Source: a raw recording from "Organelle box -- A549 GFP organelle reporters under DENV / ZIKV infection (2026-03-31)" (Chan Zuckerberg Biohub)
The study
Live human A549 lung adenocarcinoma cells, each well carrying one GFP-tagged organelle marker, were imaged in 3D by spinning-disk confocal in two uninfected wells, a Dengue-infected well and a Zika-infected well.

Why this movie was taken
It is one of 9 TOMM20 fields from the Zika well (D2), part of a systematic collection across organelles and conditions; it was not chosen for what it shows. Left: GFP-TOMM20 (mitochondrial outer membrane), a maximum projection that may not span the whole cell depth, shown at gamma 0.7 with fixed contrast; the brightest parts can saturate. Right: label-free phase, one plane, of the same field. Scale 0.352 µm per pixel (each panel about 210 µm wide). Only 4 frames, at 0, 6, 12 and 18 h after the first; filming began a few hours after virus was added, exact time and dose not given. No channel reports which cells are infected. Cells can move, divide or detach unseen between frames. Bleaching, drift and focus are uncorrected. Fields of one well may overlap and are not independent replicates.

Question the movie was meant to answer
Do the distribution, shape or brightness of the mitochondrial marker, or the cells' number and appearance in phase, change over 18 h in the Zika-infected well, and would any change differ from uninfected wells?

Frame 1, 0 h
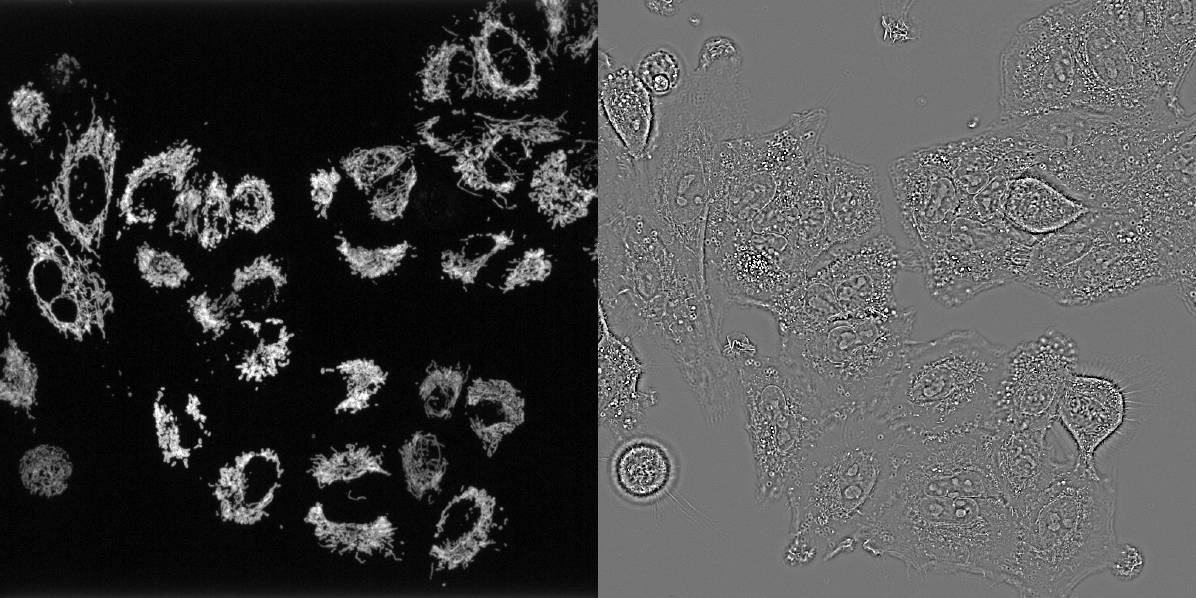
These A549 cells, lung epithelial tumour cells, spread in flat islands. GFP-TOMM20, a receptor subunit of the protein import complex, outlines each cell's mitochondria. Mitochondria normally form a dynamic network, in which mitofusins and OPA1 join tubules, DRP1 divides them and microtubule motors distribute them. Zika virus replicates on remodelled ER, which contacts mitochondria. In other work Zika fragmented mitochondria in neural stem and glioma cells by 24 h (PMC7785723), while dengue has been reported to cause either elongation or fragmentation (PMC12469820), so neither outcome can be assumed here.

Hours after virus addition, most cells remain spread and attached, with intact nuclei and nucleoli in phase. Their mitochondria gather around or to one side of the nucleus, leaving broad peripheral lamellae nearly empty. Network shape already varies: two cells at the left edge of the central island and many in the right island hold long, fine tubules, whereas much of the central and lower islands holds short, thick, crowded rods. Uninfected fields show a similar mixture, so these rods alone do not mark infection; metabolic state, cell cycle or marker expression could set them.

A few cells are rounded or contracted, some trailing retraction fibres. One round cell has dimmer, evenly dispersed mitochondria, compatible with mitosis or detachment. One contracted cell in the right island expresses almost no marker. Granules and vesicles fill many cytoplasms, but phase does not identify them. This is the baseline for later changes.

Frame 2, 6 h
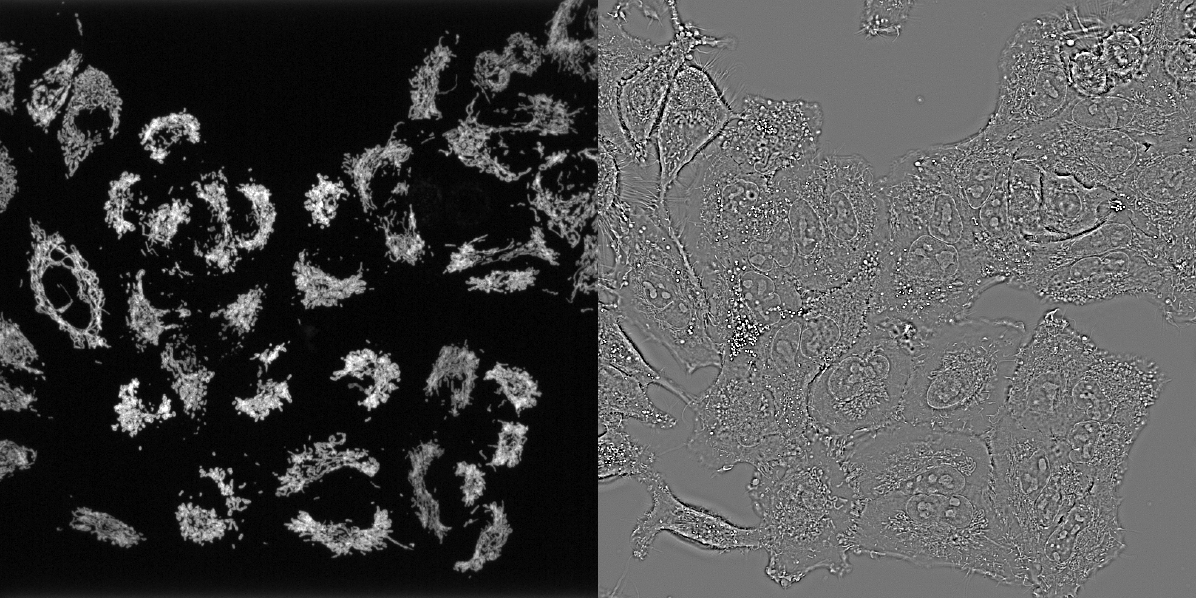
The culture behaves like a living, growing epithelial sheet rather than one dying from infection: cells remain attached, cell cover rises from about 70% to 78% of the field, and the two central islands have spread until their edges meet. Division probably contributes. The single contracted, marker-poor cell of the right island has been replaced by two adjoining marker-poor cells, and at upper right a pair of rounded cells with dimmer, ring-like mitochondria looks like recent daughters. The isolated round cell has gone; an elongated, attached cell with similarly dim mitochondria lies nearby and may be the same cell respread. The contracted cell with retraction fibres at the lower island's edge is no longer recognisable, and flat cells now occupy that area.

Mitochondria still cluster beside the nuclei. At the left margin, one cell keeps long, looping tubules, while many neighbours keep short, thick rods, some with more detached pieces around the cluster. Local fission or transport could scatter these, but similar forms existed at 0 h and the number of separate pieces per mitochondrial area has not risen, so I see no clear field-wide fragmentation or elongation. The marker-poor pair shows only a faint perinuclear signal, which indicates low expression, not missing mitochondria. Infection may be progressing without visible cytopathic effect, or many cells may be uninfected.

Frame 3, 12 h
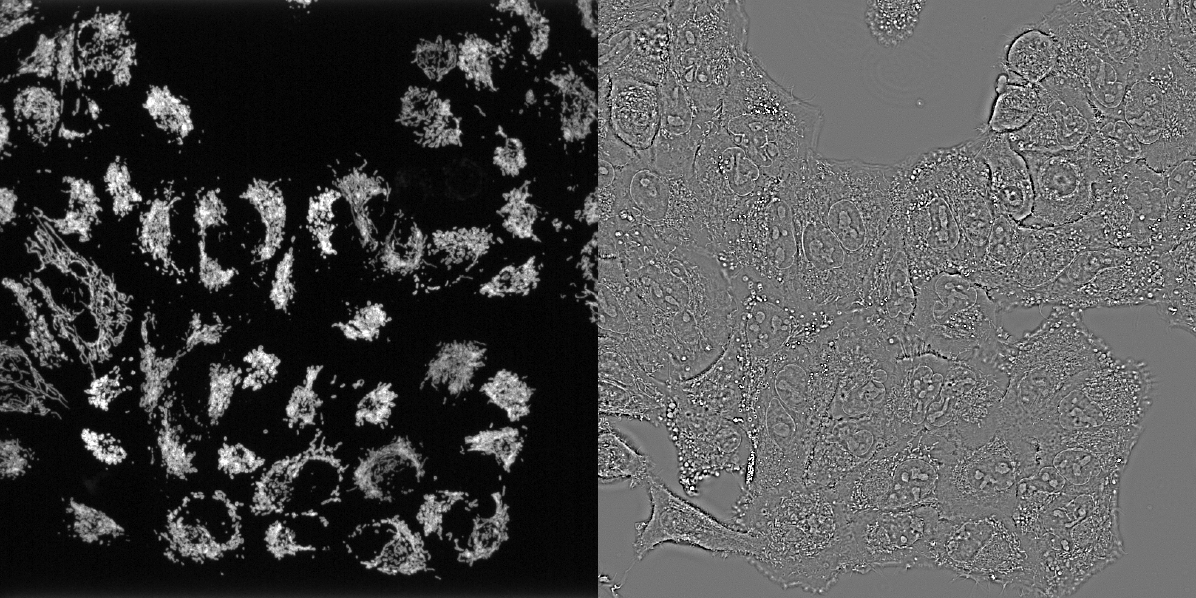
The sheet is still growing and packing more tightly: cells have closed most of the gap between the left-hand and central islands and bridged most of the one between the right and lower islands, and the lower centre now holds more, smaller mitochondrial clusters. Division and inward migration could both contribute, but six-hour gaps prevent reliable lineage tracing. At the lower left, one brightly marked cell with thick rods at 6 h gives way to two equally bright clusters, each with about half its mitochondrial area, beside two nuclei: probably a division.

Mitochondrial shape now differs more sharply between cells. At the left margin, spread cells carry long, looping tubules. Many others, most clearly in the lower centre, hold compact clusters of short, thick beads, some outlined by TOMM20 as tiny rings, as an outer-membrane marker should show once mitochondria are wide enough to resolve. Pooled over the field, separate pieces per mitochondrial area have risen by about a fifth since 6 h, so a modest shift toward shorter mitochondria reaches beyond one corner, though cells still differ. One uninfected field rose almost as much over this interval, so it is not yet distinctive. DRP1-driven fission, reduced fusion or swelling could produce it.

Phase shows spread cells with intact nuclei. A few rounded cells at the upper-right island edge could be dividing, respreading or detaching; one of the two marker-poor cells has contracted, the other lies flat. Zika has caused no obvious widespread cell loss here, though this cannot show which cells are infected.

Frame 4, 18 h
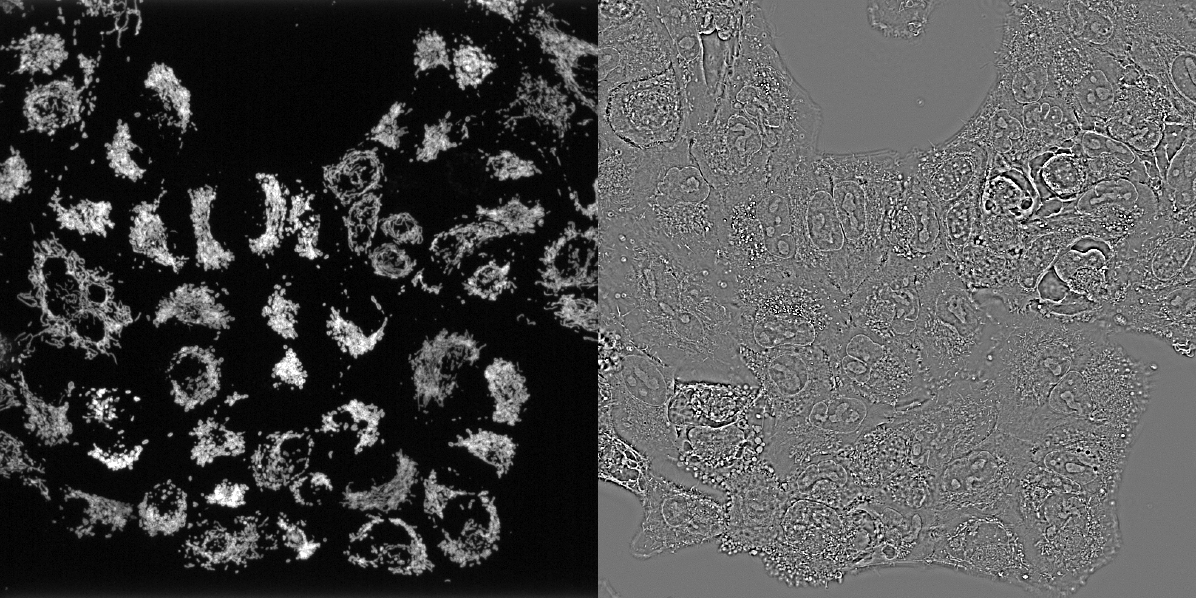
Mitochondria have now become shorter and thicker across much of the sheet, and in a few cells this accompanies visible stress. Separate pieces per mitochondrial area are about a fifth above 0 h and have risen in every quarter of the field; much of the right island, tubular at 0 h, now holds compact clusters. Two other Zika-well fields changed the same way, by roughly 20% and 60%, while three uninfected fields that also filled in did not change or fell slightly, so crowding alone is an unlikely explanation. Fission, lost fusion or swelling could all produce it.

The strongest case is a neighbouring pair at the lower left, probably sisters: one has scattered bright beads, the other a beaded crescent, and phase shows contracted, sharply outlined, granular bodies. Early death or a failing cytoskeleton could explain this. They are not alone: cells along the lower edge hold scattered beads or contracted, vesicle-bearing profiles, and in the right island the two marker-poor cells are contracted or rounded. The left-margin cell keeps its looping network, and two small cells right of centre keep fine tubules and may be recent daughters, though no division was seen.

Some right-island cells border large, clear, sharp-edged spaces. Zika causes ER-derived vacuoles in other cells (PMC6971992), but these may be gaps left by contracting neighbours. The sheet still fills in without mass loss. In other work A549 cells began rounding about 24 h after Zika infection (PMC9431523), so this may be early cytopathic effect; without an infection marker that remains a guess.

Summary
A549 cells continually reshape their mitochondria: fusion joins tubules, DRP1-driven fission divides them, and microtubule motors gather them near the nucleus. Zika remodels the neighbouring ER and could disturb this balance.

At 0 h the cells formed separate, spread islands. Most mitochondria clustered beside nuclei, as short rods in many cells and long tubules in others, a mixture also present in uninfected fields. By 6 h the central islands had joined, and paired cells in the right island suggested recent divisions. By 12 h the sheet had closed more gaps and held more, smaller mitochondrial clusters, probably through division plus inward migration; beads became commoner while a left-margin cell kept a looping network. At 18 h the sheet was denser still, short, thick mitochondria were widespread, and a few cells were contracted: a beaded lower-left pair, marker-poor cells in the right island and cells at the lower edge. Most nuclei looked intact, so any infection caused no mass cell loss.

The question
With uninfected fields for comparison, the answer differs by feature. Shape: from 0 to 18 h, separate mitochondrial pieces per mitochondrial area rose by about 20% here and by about 20% and 60% in two other Zika-well fields, against 0 to −4% in three uninfected fields; isolated mitochondria also became rounder and thicker in the Zika fields. The shift is toward shortening, uneven between cells, and I see no elongation. The contrast weakens under stricter segmentation and most in one Zika field, so confidence is moderate. Distribution: mitochondria stay beside nuclei, in tighter clusters as cells crowd. Brightness: typical TOMM20 signal within mitochondria was unchanged here; total signal rose about a third with cell number, as in uninfected fields (about 40–55%). Growth: mitochondrial clusters rose about 1.9-fold, against 1.6–1.9-fold uninfected, so Zika has not visibly slowed filling-in. A few rounded or blebbing cells also occur uninfected. One Zika well cannot separate infection from well-to-well differences, and no marker shows which cells are infected.

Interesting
1. Mitochondrial shortening spreads across the Zika-well fields (12–18 h) but not the uninfected ones. It could be virus-driven loss of fusion, as reported with mitofusin 2 loss in Zika-infected neural cells (PMC7785723), a response to interferon, or a well effect. Replicate wells, viral envelope or dsRNA staining of the same cells, and mitofusin and DRP1 measurements would separate these.

2. The most severe beading is in two lower-left neighbours, probably daughters of one brightly marked cell. They could share an infection or a high TOMM20 dose, or be dying for another reason. The beading and contraction are clear; the cause is unknown. Frequent imaging with membrane-potential and caspase dyes, then viral staining, would test this.

3. A broad left-margin cell, probably the same one from 0 to 18 h, keeps looping tubules around what may be several nuclei or nuclear lobes. It may be polyploid or senescent, hyperfused, or simply uninfected. Another Zika field also has a large spread cell that stays tubular. Measuring DNA content, cell area and viral antigen would distinguish these.

4. Sharp-edged clear spaces at 18 h surround contracting, marker-poor right-island cells. They could be intercellular gaps, vacuoles, or one cell engulfing another. Confidence is low. Membrane and ER labels in 3D, with viral staining, would distinguish them.

